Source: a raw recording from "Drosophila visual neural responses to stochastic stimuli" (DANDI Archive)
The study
The authors image neurons of the motion-detection circuit in the optic lobe of living fruit flies during visual stimulation. They alter ion channel expression in single cell types to ask how the timing of excitatory and inhibitory inputs bears on the speed tuning of the direction-selective T4 and T5 cells.

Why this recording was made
It is one of many in the collection and serves as a control, from a female fly with no manipulation listed (Mi1_GC6f). Other recordings include flies with altered channels in Mi1. Mi1 neurons, excitatory medulla inputs to T4, carry GCaMP6f (brighter when calcium rises; two-photon, 930 nm). There is one grayscale fluorescence panel. The clip covers 0 to 59.69 s in 195 frames, each an average of 4 raw frames (about 0.31 s per frame at the stated 13 Hz; the series header's 3 Hz is taken as an error), so faster changes are blurred. It is an excerpt, raw frames 5431-6210 of 11576. What was shown to the fly during it is not stored. Stored frames appear already motion-corrected, so jumps or black margins may occur; bleaching is uncorrected. Contrast is fixed, with 1 px smoothing. Horizontal stripes or uniform flicker are probably stray stimulus light. Scale and orientation are not recorded. The clip was not chosen for its content and may be uneventful.

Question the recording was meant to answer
How does calcium in unmanipulated Mi1 neurons vary over time during a visual stimulus session, and where in the imaged cells?

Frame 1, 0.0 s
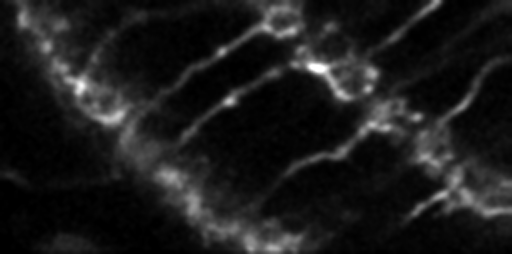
Mi1 neurons repeat once per visual column, each sending a slender axon through the medulla that branches in layers M1, M5 and M9/10. Other work shows that L1, depolarized in the dark, releases inhibitory glutamate onto Mi1. A brightness increase hyperpolarizes L1, so Mi1 is released from inhibition and depolarizes, then excites T4 dendrites in M10 with acetylcholine. Direct L1 input is not the whole story, since GABAergic inhibition also contributes and Mi1 still responds to ON when only its own GluClα receptors are removed [PMC6845231]. GCaMP6f follows the resulting calcium, which is slower than voltage. This control asks when and in which compartments calcium rises in unmanipulated cells, a reference for flies with altered channels.

The plane cuts several neighbouring columns: their axons run roughly parallel between a nearly continuous band of arbors and a second row of separate, ring-like clusters, with further axon segments leaving that row on its far side. A faint fibre and a rounded profile, probably a cell-body fibre and a soma, lie outside the band. Another recording from this fly shows the same order, with several somata outside the first band, then axons, a second band and more axons. The first band is therefore probably M1, the second row M5, and the far axons are probably heading for M9/10.

Baseline GCaMP fluorescence outlines arbors, axons and varicosities. The brightest site is where one axon meets its arbor in the second row. That could reflect local calcium, but also more indicator or thicker membrane-bound volume in focus, so one frame cannot establish activity.

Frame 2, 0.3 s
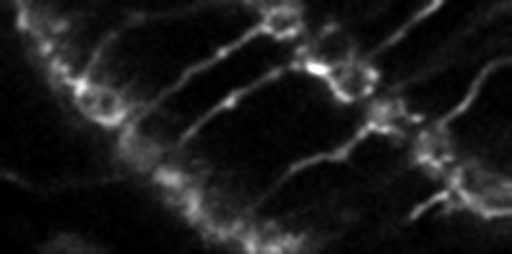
Mi1 calcium held nearly steady across this interval, with no column or layer clearly rising or falling. The hot spot where one axon meets its probable M5 arbor looks slightly larger, and the core of the neighbouring arbor looks a little fuller. Both differences are small enough to be noise or a slight focus shift, since the fine branches of that arbor also change shape, and the hot spot is close to the display ceiling, which could hide part of a real rise.

The same axons, varicosities and arbor branches keep their relative brightness, so the pattern is more than a momentary fluctuation. It could reflect where indicator and neurite volume are concentrated, or a standing calcium level. Mi1 is known to signal with graded voltage changes, so sustained calcium is plausible. A response much shorter than the 0.3 s average could also be blurred out here.

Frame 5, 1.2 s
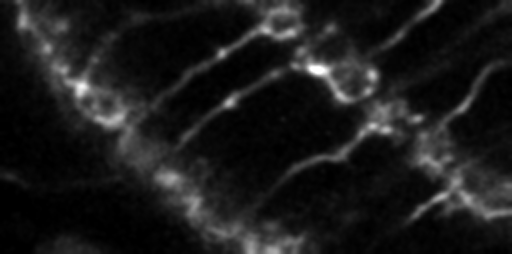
Mi1 calcium stayed close to a steady level for another second, with no column or layer showing a sustained rise or fall. The slight enlargement of the hot spot and the fuller core of the neighbouring probable M5 arbor did not last: both are slightly reduced by 1.2 s, so those earlier differences are best treated as fluctuation rather than the start of a response.

The fine processes around these arbors soften and sharpen while a faint axon beyond them becomes a little easier to see, which fits a small focus shift better than calcium moving between compartments. Axon varicosities and the arbor rim stay the brightest parts of their columns. If a stimulus was on, it probably did not drive a strong, lasting ON response in these cells. Without the stimulus record, constant light, darkness or rapid flicker averaged over each frame would be hard to tell apart.

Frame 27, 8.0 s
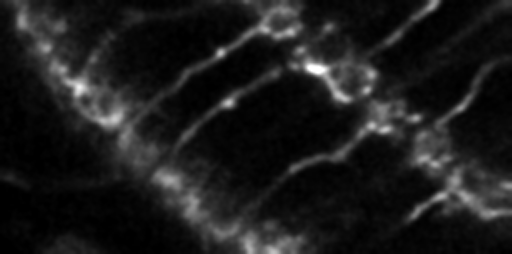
Mi1 calcium stayed near its earlier level for almost seven more seconds, with no lasting rise common to the columns and no sign of one column responding after another, as a passing bright edge might produce. GCaMP6f signals generally decay within about a second, so neurites that stay this constant reflect either a maintained calcium level or the uneven distribution of indicator and membrane, rather than the tail of one earlier response.

The probable M5 arbor keeps its bright rim and dim interior throughout, which favours anatomy as the source of that pattern. Mi1 processes probably surround unlabelled column partners there, perhaps including L1 terminals, which other work places in M1 and M5.

By 8.0 s, one axon is easier to follow toward the continuous arbor band while its neighbour fades just before its M5 arbor. These opposite changes, with a slight shift of the tissue, suggest a small change of focal plane rather than calcium moving along axons.

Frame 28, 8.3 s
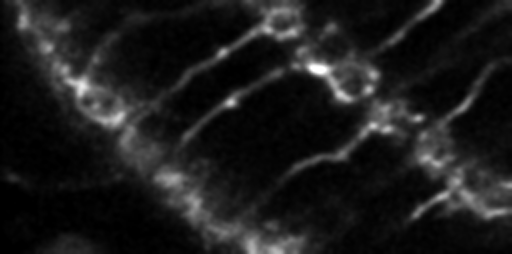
Mi1 calcium did not change detectably over this 0.3 s: the hot spot, the beaded rim of its probable M5 arbor and the axon varicosities keep nearly the same relative brightness, and no column departs from the others. Small gains and losses along single axons, including the one leading to the hot spot, are no larger than the flicker between any two neighbouring frames, so they show neither calcium spreading along a fibre nor a sudden change of depth.

The whole set of neurites jumps sideways together. Slow sideways drift came before it, so this is probably a step of the motion correction rather than a sudden brain movement.

In the probable M1 band, one arbor resolves as a ring around a dim centre. Mi1 branches there probably wrap unlabelled column partners, as in the second row. The rounded profile beyond the band remains visible and fits a soma, which favours M1.

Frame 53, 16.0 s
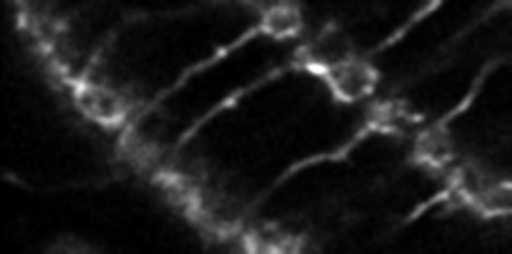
Mi1 calcium again shows no clear response over nearly eight seconds: the hot spot, the beaded rim of its M5 arbor and the neighbouring arbors vary by only a few percent, and no column rises and then decays. Other work shows that each Mi1 cell responds mainly to light in its own small patch of visual space, so a strong local stimulus should make columns diverge. Here they keep their relative brightness. Weak or rapidly alternating drive remains possible, because GCaMP6f and the frame averaging would smooth small, brief fluctuations, and the hot spot is clipped by the display, which could hide some.

Slow, opposing changes run along the neurites instead. By 16.0 s the hot-spot axon has weakened by about a tenth just before its arbor, and the middle of the curved fibre beside the band's ring-like arbor by somewhat more. Meanwhile the axon segment beyond the hot-spot arbor, probably the same cell, has strengthened by several percent. A calcium change should not dim one side of an arbor and brighten the other while the arbor holds steady, so a slow drift of the focal plane is the likelier cause.

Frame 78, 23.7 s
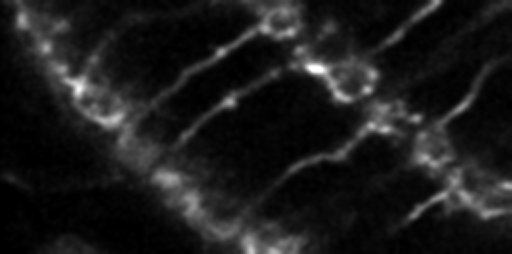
Mi1 calcium again stayed close to its standing level for almost eight seconds. No arbor, varicosity or axon rises and then decays over several frames, as a GCaMP6f response to a strong light step would, and the columns largely keep their relative brightness in both layers. Most compartments sag together by about 2 to 4% by the end of the interval, and the first M5 arbor by about 6%. So small a drift could be baseline calcium, mild bleaching or focus, and it is not a response in any one column.

The curved fibre beside the band's ring-like arbor can be traced through the interval when a few frames are averaged, and its strength hardly changes. Its apparent fading in single frames is mostly noise in a thin, dim process, which makes the calcium drop left open earlier unlikely. Weak, rapid or opposing light changes could still be driving small Mi1 signals that average out here, so this steadiness does not show that the cells are silent.

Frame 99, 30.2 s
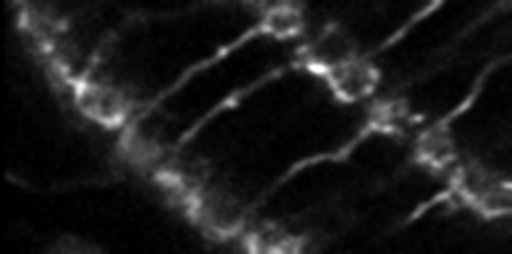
Mi1 calcium still shows no response over these 6.5 seconds: the M5 arbors, the hot spot and the axon varicosities keep their relative brightness, and nothing rises and then decays across columns. The slight shared sag reverses by 30.2 s, leaving most compartments back within about 1 to 3% of their earlier level.

The more useful evidence is anatomical. The thin fibre outside the continuous band can be traced most of the way to the band throughout, as it could from the start, and at its inner end it turns into the band's edge. Single frames make it seem to come and go because it is so dim. Its brightness does not vary opposite to that of the curved fibre, so the two give no sign of a tilting focal plane. The sideways jump of the tissue at 30.2 s is probably a motion-correction step, because a black margin appears with it.

Mi1 neurons normally send no process beyond M10, but their cell-body fibres enter the medulla through M1. The outer fibre therefore strengthens the M1 reading of the band, unless it belongs to another labelled cell.

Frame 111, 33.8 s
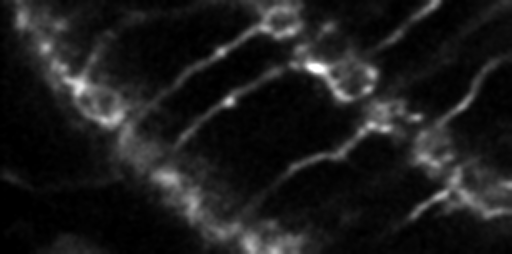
Mi1 calcium again shows no response: no M5 arbor, axon or M1 branch rises and then decays. The beaded rim of the hot-spot arbor is slightly dimmer at 33.8 s than at 30.2 s, but it flickers by about as much in between, so this is not a convincing calcium fall.

The plane through the axons does change. The hot-spot axon just before its arbor brightens by nearly a fifth, and the distal part of another axon beyond M5 by about a third. The segment leaving the hot-spot arbor, probably the same cell, loses roughly 15 to 20% along its nearer stretches. These changes undo much of the slow drift seen over the first 16 seconds, as if the focal plane had moved back toward its starting depth. Calcium rising on one side of an arbor and falling on the other, with the arbor nearly steady, is a much less likely reading.

The ring-like arbor in the probable M1 band keeps its dim centre, and the outer fibre remains traceable to the band.

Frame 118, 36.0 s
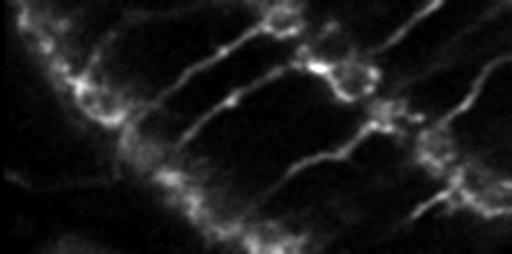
Mi1 calcium again holds near its standing level for about two seconds: the hot spot, the beaded rim of its M5 arbor, the axon varicosities and the neighbouring columns vary no more than they do between adjacent frames, and nothing rises and then decays.

The outer fibre and its turn into the probable M1 band stand out more in the single frame at 36.0 s, but averaged over neighbouring frames the fibre has the same strength as before. A faint axon beyond the M5 row behaves in the same way. The whole tissue jumps sideways at this moment, but a black margin appears with the jump, so it is probably a motion-correction step and gives no evidence of a change in depth.

The turn is a steady part of the anatomy. It fits a cell-body fibre joining its Mi1 neuron at M1 and modestly strengthens that layer assignment, although overlap with another labelled cell remains possible.

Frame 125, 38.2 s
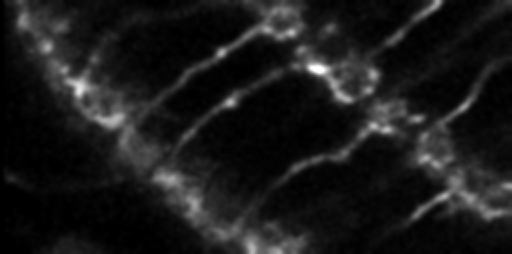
Fluorescence in the Mi1 cells begins to slip at the end of this interval. By 38.2 s most arbors and axons are about 3% below their level at 36 s, and the first M5 arbor and the central M5 cluster somewhat more. No column rises and then decays.

The thin neurites say more about the cause. The hot-spot axon loses nearly a fifth of its signal just before its arbor, and the distal part of another axon beyond M5 loses about a quarter. The segment leaving the hot-spot arbor gains at the same time, most strongly next to the arbor. If both segments belong to one Mi1 cell, as their alignment suggests, calcium would have to fall on one side of the arbor and rise on the other. A shift of the focal plane explains this more simply.

The hot-spot axon and the next axon along the M5 row can both be traced almost to the probable M1 band. This supports M1 and M5 branches in these columns belonging to the same Mi1 cells, so a response could later be compared between layers within one neuron.

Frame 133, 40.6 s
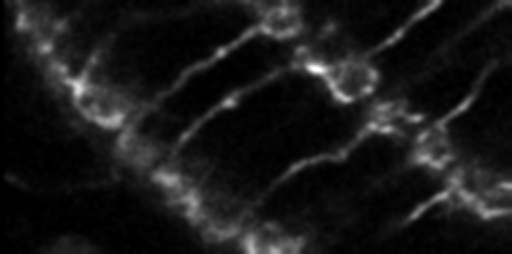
The reporter signal is now falling across most of the imaged Mi1 cells, though by different amounts. Between 38.2 and 40.6 s the first M5 arbor loses about an eighth of its signal, the hot spot, the central M5 cluster and the axons about 6 to 9%, and much of the probable M1 band 3 to 4%. The hot-spot arbor's rim and the M5 arbors farthest along the row hardly change.

The segment leaving the hot-spot arbor brightens strongly, by more than a tenth overall, while the axon entering that arbor dims. That mixture favours the tissue moving through the focal plane over one calcium fall shared by all columns. A small real fall could be mixed in, for example if the screen darkened and L1 inhibited Mi1 again, but it cannot be separated here.

The outer fibre dims with the rest but still turns into the probable M1 band, as a cell-body fibre would.

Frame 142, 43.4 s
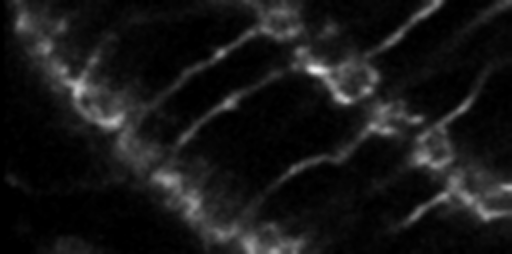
The fall in Mi1 fluorescence steepens. By 43.4 s the arbors and axons average about 15% below the level they held until 36 s. The first M5 arbor has lost about a third, the hot spot about a sixth, and much of the M1 band between 10 and 18%, while the M5 arbors farthest along the row have lost only about 6%. The dim tissue between the neurites falls too, so the change is not confined to particular Mi1 branches.

Its slow course, over about six seconds so far, and its unevenness argue against a single light-driven drop in calcium. In another recording from this fly, Mi1 fluorescence shifts by 20 to 40% within one to three seconds, and M1, M5, axons and somata shift together. Here the segment beyond the hot-spot arbor is still brighter than at 36 s, the axon entering the arbor is much dimmer, and the tissue drifts sideways over the same seconds. Probably the brain is moving in depth, though some real calcium fall in these cells cannot be excluded.

The outer and curved fibres dim as well, with no fibre appearing or vanishing on its own.

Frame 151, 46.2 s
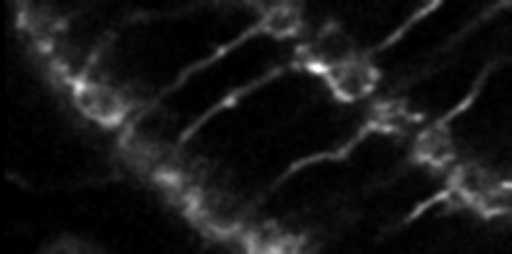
Mi1 fluorescence reaches its lowest level here, about 19% below the earlier level on average between 45 and 47 s. The first M5 arbor is down by more than a third and that column's axon by about a quarter, against about 5% in the M5 arbor farthest along the row. The segment beyond the hot-spot arbor, which had brightened, now falls back, so the plane is still changing. No column shows the rise and decay of an ON response.

The curved fibre can be followed from the ring-like M1 arbor in a long arc toward the M5 row, as in earlier frames, though more faintly. It is probably an axon curving through the plane. The first M5 arbor already has a straight axon reaching the band, and each column normally has one Mi1 cell, so the curved fibre more probably serves a neighbouring column.

The rounded profile outside the band is slightly brighter than at 43.4 s, while the first M5 arbor dims further. Its smooth, dim interior fits a soma partly in the focal plane, adding modest support for M1, and its independent course is another sign of a depth change rather than calcium common to all cells.

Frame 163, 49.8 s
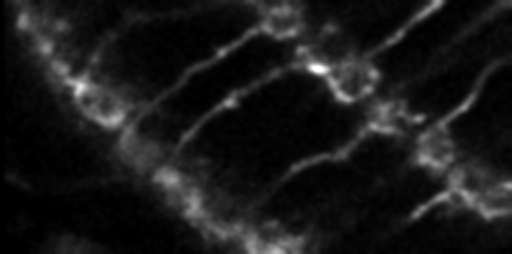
Mi1 fluorescence starts to recover. From about 47 s the arbors and axons rise together, from about 19% to about 12% below the earlier level by 49.8 s, and the first M5 arbor from a deficit of more than a third to about a quarter. The recovery is as gradual as the fall, taking seconds in every column, and it has no ordered spread from one column to the next. It fits the tissue drifting back toward its former depth better than a burst of ON responses, although returning calcium could contribute.

The hot-spot column is well traced at 49.8 s. The axon regains about a fifth of its signal just before the arbor and runs almost unbroken from the probable M1 band to the hot spot, and the segment leaving the far side of M5 nearly meets the arbor. This fits one Mi1 axon branching in M5 on its way to M9/10.

The first M5 arbor's straight axon can still be followed to the band, as can the curved fibre's arc beside it.

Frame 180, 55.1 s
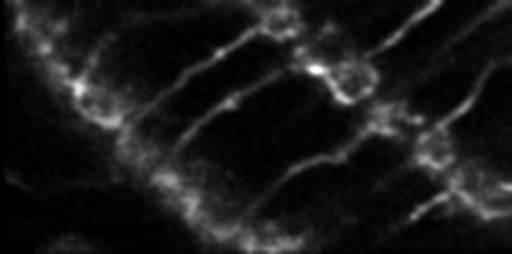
Mi1 fluorescence continues its slow recovery over these five seconds, from about 12% to about 6% below the level before the dip. The first M5 arbor still lags at about 14% below, the M1 band at up to 8%, and the last arbor in the M5 row, which hardly dipped, does not recover further. Nothing rises and decays as a single GCaMP6f response would.

The columns do not return to their original pattern. The segment beyond the hot-spot arbor is now about a fifth brighter than in the first half minute, while the hot-spot axon just before its arbor stays clearly weaker than it was at 36 s. This lasting rearrangement within one probable Mi1 cell is what a new resting depth would leave, and a calcium fall and recovery alone would not produce it.

The fullness of the hot-spot arbor's core varies from frame to frame within noise. The next axon along the row reaches close to the probable M1 band at 55.1 s, but its last stretch is too dim to call this a lasting change.

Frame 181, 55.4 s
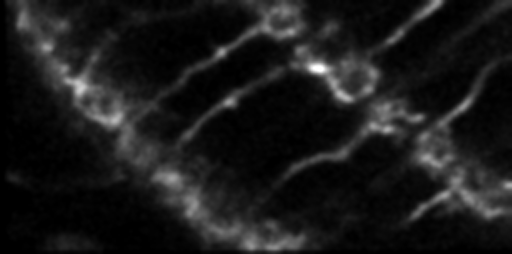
Mi1 calcium shows no response over this 0.3 s: the hot spot, the arbors and the axons in every column stay within a few percent. The core of the hot-spot arbor is slightly dimmer than at 55.1 s, but by no more than its usual flicker, so neither calcium nor fine branches need have moved.

The next M5 arbor shows separate branches around small dim gaps, and the swelling at its far tip looks longer and better joined to the arbor. It is probably a bouton-like ending on a side branch of that Mi1 cell, though the link is near the noise.

The last stretch of that column's axon toward the probable M1 band is harder to see. The tissue jumps slightly between the two frames and a black margin widens with it, so the jump is probably a motion-correction step. One noisy frame of a dim process then gives little reason to invoke a change in depth or in calcium. The outer fibre is present in both frames.

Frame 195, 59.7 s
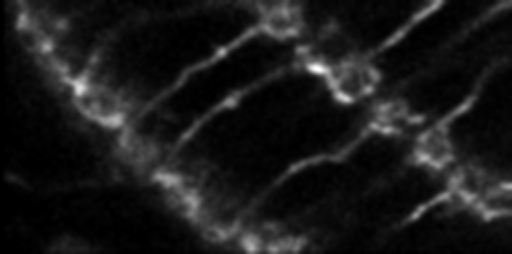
Mi1 fluorescence ends the clip without a clear response, but the columns are drifting apart again. Between 55.4 and 59.7 s the hot spot loses about 6% and the axon entering it nearly a fifth just before the arbor, while the segment leaving that arbor gains several percent more and the M5 arbor farther along the row gains slightly. The beaded rim of the hot-spot arbor holds nearly steady. Opposite changes within one probable cell again point to the focal plane moving.

By 59.7 s, the hot-spot axon and the next one can both be traced to the probable M1 band. Beyond M5, the farther part of one axon fades while a fainter neighbour becomes clearer. The bouton-like swelling persists, but its link to the arbor varies within noise.

Over this minute, unmanipulated Mi1 cells hold a nearly steady level until about 36 s, then lose about a fifth of their fluorescence over some nine seconds and regain most of it by about 56 s. The dip is uneven and probably mostly a change of depth, with some calcium fall not excluded. Small or fast signals may be averaged out, and without the stimulus record neither the steadiness nor the dip can be called silence or a response.

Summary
Mi1 neurons carry ON signals through each visual column. Other work shows that brightening relieves them of L1's glutamatergic inhibition, with GABAergic inhibition also contributing [PMC6845231], so they depolarize and excite T4 in M10. Here several neighbouring Mi1 columns kept a nearly constant calcium-reporter level until about 36 s, within a few percent in most compartments. Fluorescence then fell across most of the cells, reached about 19% below its earlier level at 45 to 47 s, and recovered to about 5% below by about 56 s. GCaMP6f stayed strongest where one axon meets its probable M5 arbor. No column showed the quick rise and decay of a strong ON response, and columns did not respond in sequence.

The dip was uneven. The first M5 arbor lost more than a third and its axon about a quarter, while the arbor farthest along the row lost about 5%. The segment leaving the hot-spot arbor brightened as the axon entering it dimmed, and the original pattern did not fully return. Slow brain movement in depth explains this best. A smaller real calcium fall may be mixed in. Weaker shifts of the same kind occurred in the first 16 s and around 34 s. The thin outer fibre and the curved fibre were present throughout; their apparent coming and going in single frames is mostly noise. The outer fibre, the probable soma and the layout of another recording from this fly make M1 and M5 the probable layers.

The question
The movie answers this partly. Where: reporter signal marks the probable M1 band, axons, varicosities and M5 arbors, with a persistent maximum at one axon–arbor junction. Brightness alone does not show that calcium is highest there. When: the one large, lasting change is the slow dip from about 37 s and the recovery from about 47 s (compare 36.0, 40.6, 43.4, 46.2, 49.8 and 55.1 s), and it cannot be credited to calcium with confidence. Elsewhere the cells flicker together by about 2% from frame to frame. In another recording from this fly, Mi1 fluorescence shifts by 20 to 40% within one to three seconds, so changes of that size and speed would have been seen here. Stimulus responses cannot be assessed because the stimulus is unknown, frame averaging blurs fast signals, and the hot spot is clipped by the display. M9/10 output to T4 is not in view. Region-by-region traces from the raw data, aligned to the stimulus and checked for depth movement, are needed.

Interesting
1. The dip from 37 to 56 s differs between columns and reverses sign along one probable cell. I favour movement in depth, with moderate to good confidence, over a drop in light that let L1 inhibit Mi1 again. The stimulus record, or a calcium-insensitive red marker in the same cells, would decide, since movement would dim both signals and calcium only GCaMP.

2. Several Mi1 arbors form rings around dim cores, clearest in M5 throughout. The branches probably surround unlabelled column partners, perhaps including L1. I am fairly sure of the rings, but unsure of the partners. Two-colour imaging of Mi1 with L1, plus comparison with the connectome, would test this.

3. The junction between one axon and its M5 arbor stays brightest for the whole minute, even through the dip. It could be a site of sustained calcium entry, or simply a thick neurite rich in indicator. I favour structure, with low to moderate confidence. A red marker, z-stacks and mapping of calcium channels would separate these. The persistent swellings along the axons raise the same question, and presynaptic and mitochondrial markers could identify them.

